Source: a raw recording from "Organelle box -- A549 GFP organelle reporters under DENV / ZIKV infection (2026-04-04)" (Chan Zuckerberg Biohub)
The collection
Live A549 human lung adenocarcinoma cells, each well carrying one GFP-tagged organelle marker, were imaged in 3D every 6 h on a spinning-disk confocal, either uninfected or infected with Dengue or Zika virus. For this marker there is one well per condition, with 9 fields each; fields of one well may overlap and are not independent replicates.

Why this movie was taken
It is one field of the Zika-infected well (C6), not chosen for what it shows. Two grey panels show the same field. Left: GFP-tagged RPL36, a marker for ribosomes, as a maximum projection that may not span the cells' whole depth (reduced in size, gamma 0.7, fixed contrast; the brightest parts can saturate). Right: label-free phase, one plane. No channel reports which cells are infected. There are 5 frames, at 0, 6, 12, 18 and 24 h after the first; filming began a few hours after virus was added, dose not given. Cells can move, divide or detach unseen between frames. Scale 0.352 µm per pixel. No correction for bleaching, drift or focus was added.

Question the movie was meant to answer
Do the distribution and brightness of the ribosome marker, and the shape and number of the cells, change over 24 h in a Zika-infected well, and how does this compare with the Dengue and uninfected wells?

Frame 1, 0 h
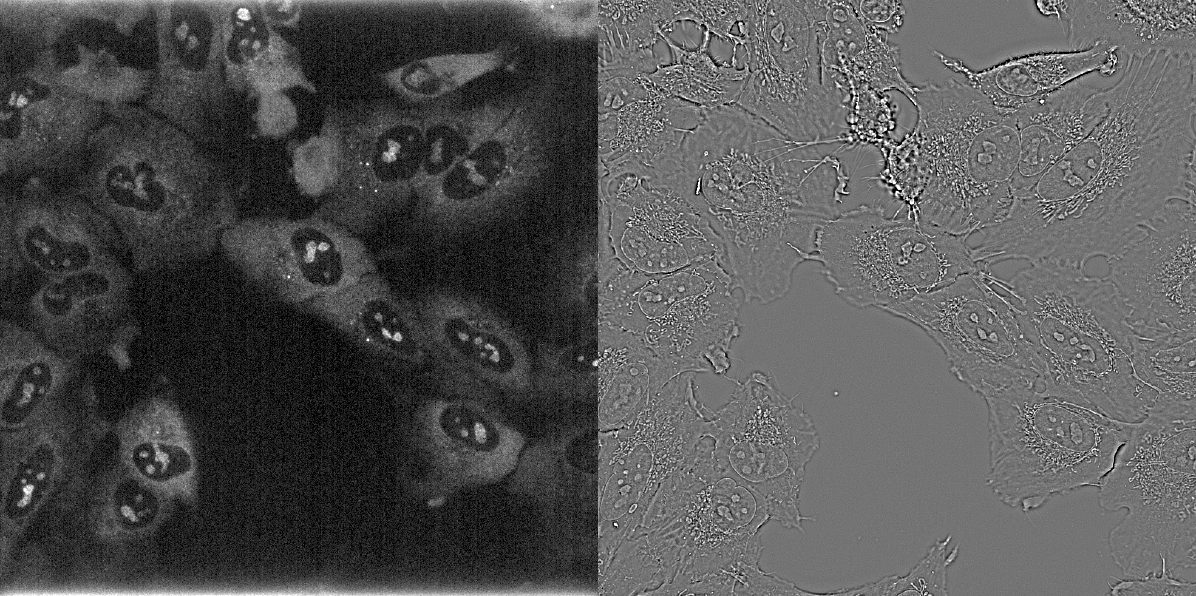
These A549 lung epithelial cells are building ribosomes and using them, and RPL36-GFP marks both stages. RPL36 belongs to the large (60S) subunit. As known from other work, it is made in the cytoplasm, imported into the nucleus, assembled with rRNA in the nucleolus, and exported in pre-60S particles that mature into translating ribosomes. That cycle fits the pattern here: most nuclei hold one to several bright nucleoli in a dark nucleoplasm, surrounded by diffuse cytoplasmic signal, and phase shows matching nucleoli.

Zika's RNA genome is translated by host ribosomes at the ER, and flaviviruses can suppress host translation (PMC5225315) and remodel the ER. The experiment asks whether infection shifts this nucleolar-cytoplasmic balance or costs cells.

A few hours after virus addition, most cells are flat, spread and granular around the nucleus, bordering a large cell-free gap. Cytoplasmic RPL36 varies between cells, which may reflect expression or thickness. A few perinuclear puncta could be lysosomes or aggregates. In the upper middle, two adjacent compact, blebbed bodies carry diffuse signal without clear nucleoli. They could be a pair leaving mitosis, when nucleoli are disassembled and the surface blebs, or dying cells; compact pairs with diffuse RPL36 also occur in the uninfected well, though with less blebbing. Nothing yet distinguishes infected cells, and ordered nucleoli do not rule out early infection.

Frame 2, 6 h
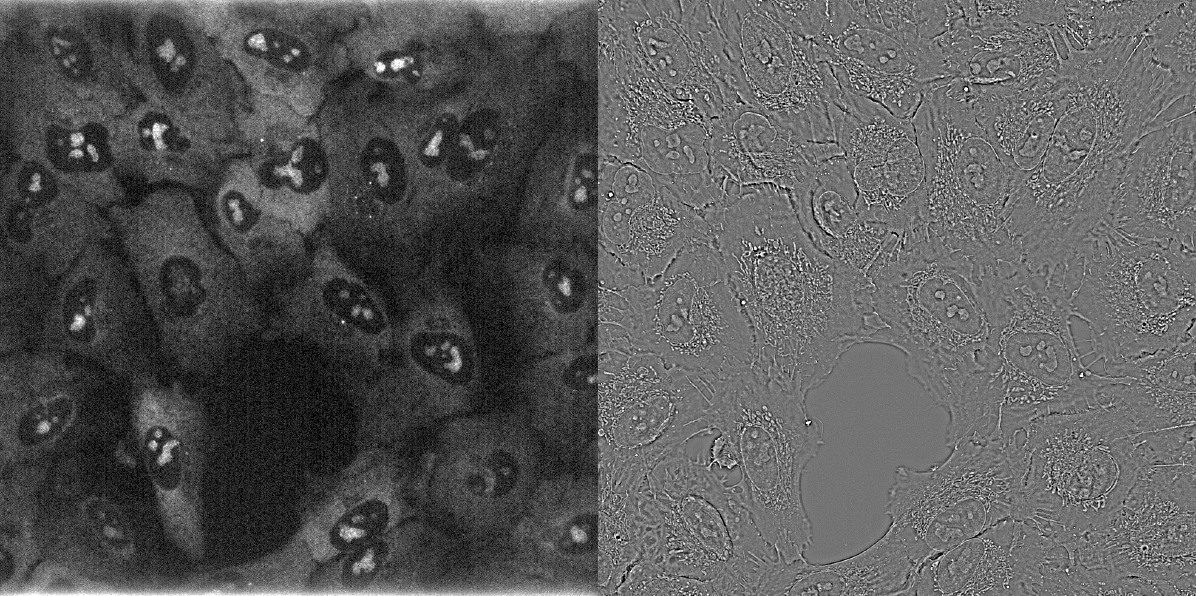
The cells are closing the gap while ribosome production continues. Flat cells have advanced from several sides, reducing the large bare area from nearly a fifth of the field to a pocket of about a twentieth, with smooth, curved edges. Uninfected cells close gaps in the same way, so this movement is their ordinary behaviour. More nuclei are in view, so migration, spreading and perhaps division outweigh any loss; with 6 h between frames, their shares are unclear.

The two compact bodies have probably re-spread after division. Where they sat, there are two neighbouring spread cells with relatively bright cytoplasmic RPL36 and distinct nucleoli, and no obvious remnants. That is what daughters that have rebuilt their nucleoli would look like. Detachment and replacement by neighbours remains possible.

Most nuclei keep bright nucleoli in dark nucleoplasm, so 60S assembly shows no field-wide disruption. A few have dim nucleoli, but expression or focal depth could explain that. This field thus shows no clear Zika effect yet.

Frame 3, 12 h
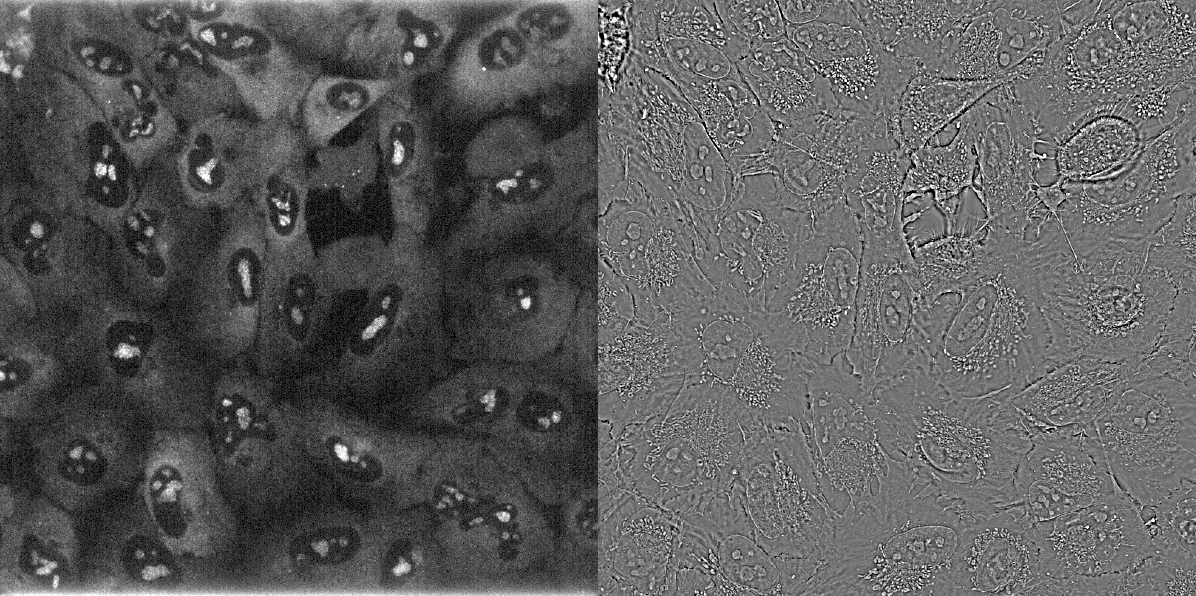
The cells have closed the pocket seen at 6 h and are now a crowded, nearly continuous sheet. Flat cytoplasm with nuclei fills that space, and more nuclei are in view, so migration and probably division still outpace loss.

The sheet is not fully stable: a smaller bare patch has opened in the upper middle, crossed by thin strands that look like retraction fibres, so a cell there has probably contracted or detached. Nearby, a rounded, thick-edged cell carries diffuse RPL36 without nucleoli, which suits mitosis, though early death is possible. A rough, bright body at the upper left edge is more likely a dying or detached cell.

Most nuclei keep bright nucleoli, so 60S assembly continues. Several nuclei are lobed, and one bends around a rounded RPL36-containing mass. In other work, flavivirus replication compartments indent nuclei in this way, but some nuclei were already notched at 6 h, so infection remains a guess.

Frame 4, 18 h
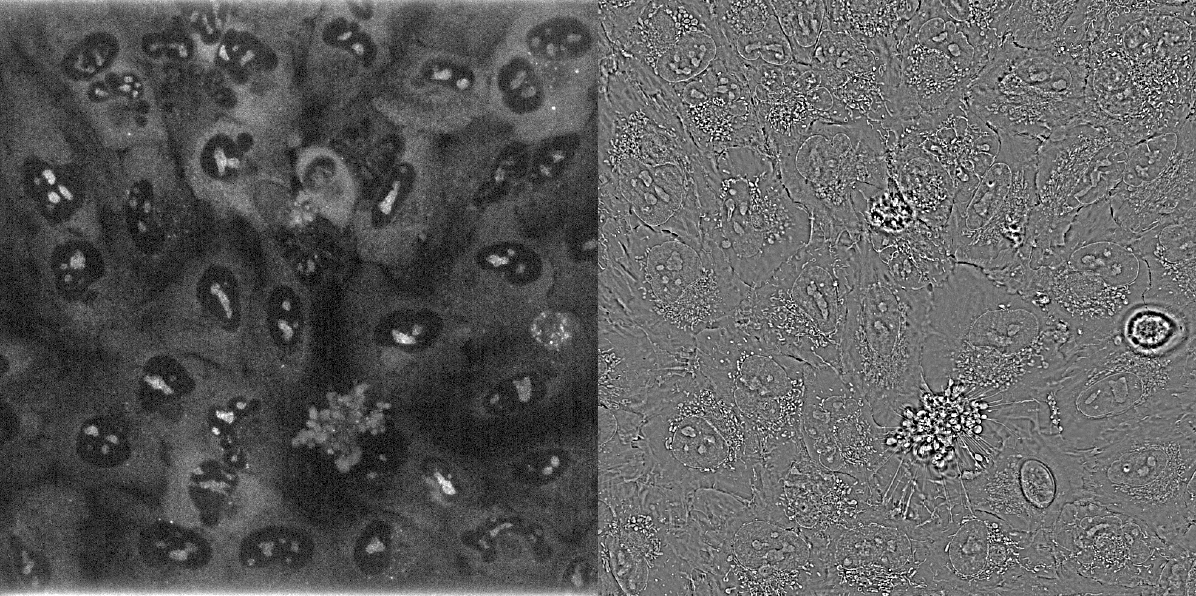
Some cells in the sheet now appear to be dying while others spread. Near the centre, a cell has contracted into a grape-like cluster of blebs, tethered by retraction fibres and filled with RPL36 but showing no clear nucleoli. This suggests apoptosis, although cells leaving mitosis can also bleb. A smaller blebbed body lies above it, and a rounded, refractile body with speckled RPL36 to the right is probably another dying or detached cell. Without an infection marker, these could be Zika's effect or background death, but uninfected fields at this time show almost no such bodies, which favours infection.

Internal membranes may also be changing. A cell near the top contains swollen, loop-like profiles and dark patches low in RPL36, and in two others the nucleus bends around a rounded mass beside it. Zika's ER-derived replication compartment can make nuclei concave in this way (PMC8699624), but nothing here identifies the masses.

My mitosis reading at 12 h stays open. Where the rounded cell sat, there are two neighbouring nuclei with modest nucleoli, but a flat neighbour already had a nucleus beneath its edge, so one of the two may be that nucleus. Neighbours have covered the bare patch, so spreading still compensates for loss.

Most nuclei keep distinct nucleoli, so ribosome assembly sites persist. Many look slightly dimmer than at 12 h, but bleaching or focus could explain that, so reduced ribosome production cannot be inferred.

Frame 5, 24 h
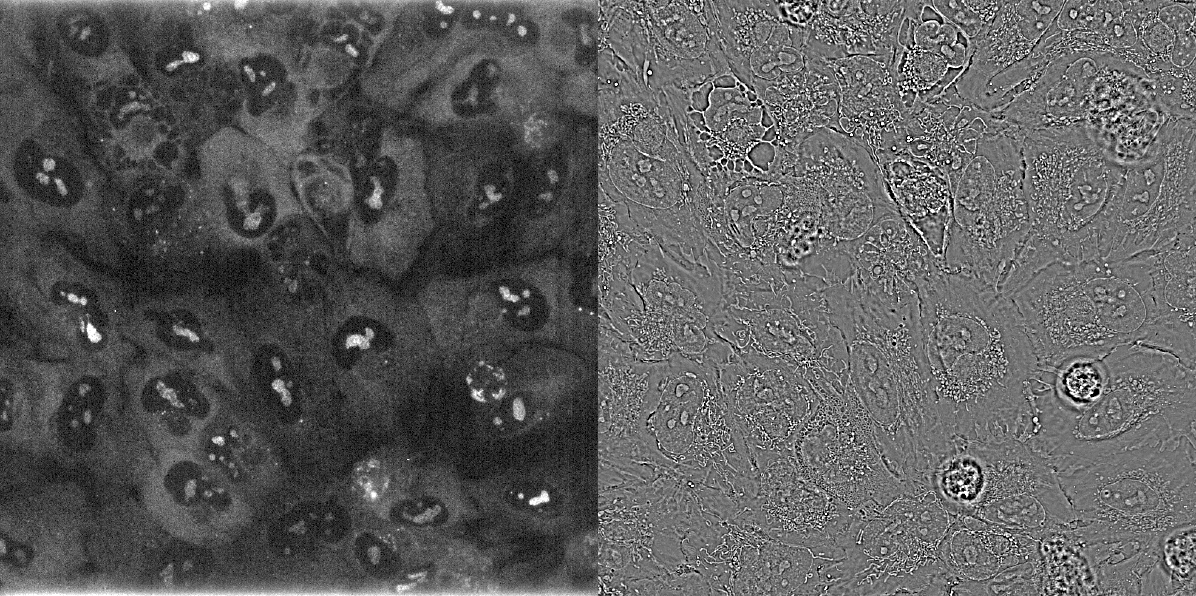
Some cells in the sheet are now swelling internally as well as rounding up. At the upper left, a cell has large, clear vacuoles around its nucleus, up to about 8 µm across, that exclude RPL36; a cell at the top is vacuolated too. In both, the nucleus bends around a rounded mass containing RPL36. Neither had large vacuoles at 18 h, though the first held a few small dark holes, so the swelling took less than 6 h. In other work, Zika expands ER-derived vacuoles in infected cells, leading to a paraptosis-like death (PMC6971992), and its replication compartment makes the adjacent nucleus concave (PMC8699624). Two uninfected fields show no such vacuoles at this time, but a Dengue field does. This is the most suggestive infection-like change so far, though not specific to Zika, and endosomal swelling could also produce it.

The blebbing cell is gone without clear daughters in its place, favouring apoptosis over mitotic exit. A compact, speckled body nearby may be its remnant. Several rounded bodies now lie over the sheet, probably dying or detached cells, while neighbours keep it nearly continuous.

Many nucleoli are as bright as or brighter than at 18 h. That argues against progressive loss of nucleolar RPL36; focus or depth better explains the earlier dimming. Ribosome assembly sites persist, though their output is not measured.

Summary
RPL36 joins 60S subunits in the nucleolus, and the exported subunits serve cytoplasmic translation, so the GFP tag reports where this ribosomal protein is, not how fast ribosomes are made or used. At 0 h, spread A549 cells with bright nucleoli, dark nucleoplasm and diffuse cytoplasmic RPL36 bordered a large gap. By 6 h they had narrowed it to a pocket, and by 12 h a crowded, nearly continuous sheet had formed by spreading, migration and probably division. Two compact bodies at 0 h had probably re-spread as daughters by 6 h. A small patch opened at 12 h, and neighbours covered it by 18 h. A rounded cell at 12 h may have divided, but the two nuclei there at 18 h do not prove it.

Stress then became more visible. A cell at 18 h had collapsed into RPL36-filled blebs and was gone by 24 h. At 24 h, two cells carried large perinuclear vacuoles, and several rounded bodies, some speckled, lay on the sheet. Most attached cells kept distinct nucleoli throughout.

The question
Cell shape changes in a way the uninfected well does not match; the ribosome pattern does not. Across all five frames, RPL36 stays nucleolar and cytoplasmic in most cells. Nucleolar signal shows no steady loss. Typical cytoplasmic signal rises as the gap closes, so the nucleolar-to-cytoplasmic ratio falls from about 3.3 to 2.7, but it also falls in two uninfected fields (3.0 to 2.6 and 3.8 to 2.4), so crowding is a likelier cause than Zika. Focus, thickness, bleaching and saturation limit these values. Nuclei in view rise from 20–25 at 0 h to about 35 by 12 h, then change little.

Blebbed, rounded or vacuolated cells appear late. Strongly rough texture in phase, which marks them, covers about 1% of this field at 0 h and 5% at 24 h. At 24 h it covers 2–6% in two other Zika fields and one Dengue field, but about 0.1% or less in two uninfected fields. Infection is therefore a likely cause, and the damage is shared with Dengue rather than specific to Zika. Infected cells are not marked, and with one well per condition a well effect cannot be excluded.

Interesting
1. Vacuoles crowd the nucleus in two cells at 24 h and exclude RPL36; similar vacuoles occur in another Zika field and a Dengue field but in neither uninfected field. They could be swollen ER, as in Zika-induced paraptosis-like death (PMC6971992), or endosomes. The vacuoles are clear, their origin uncertain. ER and endosome markers with viral envelope staining would test this.

2. Some nuclei bend around a rounded RPL36-containing mass at 12–24 h, including in both vacuolated cells. Zika gathers the ER into a ring-shaped compartment that makes nuclei bean-shaped (PMC8699624), which would fit. Other nuclei look lobed or beaded, and failed mitosis could have fragmented them. Lobed nuclei also occur at 0 h and in uninfected fields, so confidence is low. DNA, lamin, ER and dsRNA labels in 3D would separate these.

3. A compact cell in the upper middle at 18 and 24 h has bright RPL36 around and apparently across its nuclear region, with the dark nucleoplasm reduced to a crescent at 18 h and a faint rim at 24 h. It may have lost nuclear exclusion, or lie on or inside a neighbour. I favour neither. Z-stacks with membrane and nuclear-envelope markers, plus frequent imaging with a death dye, would decide.

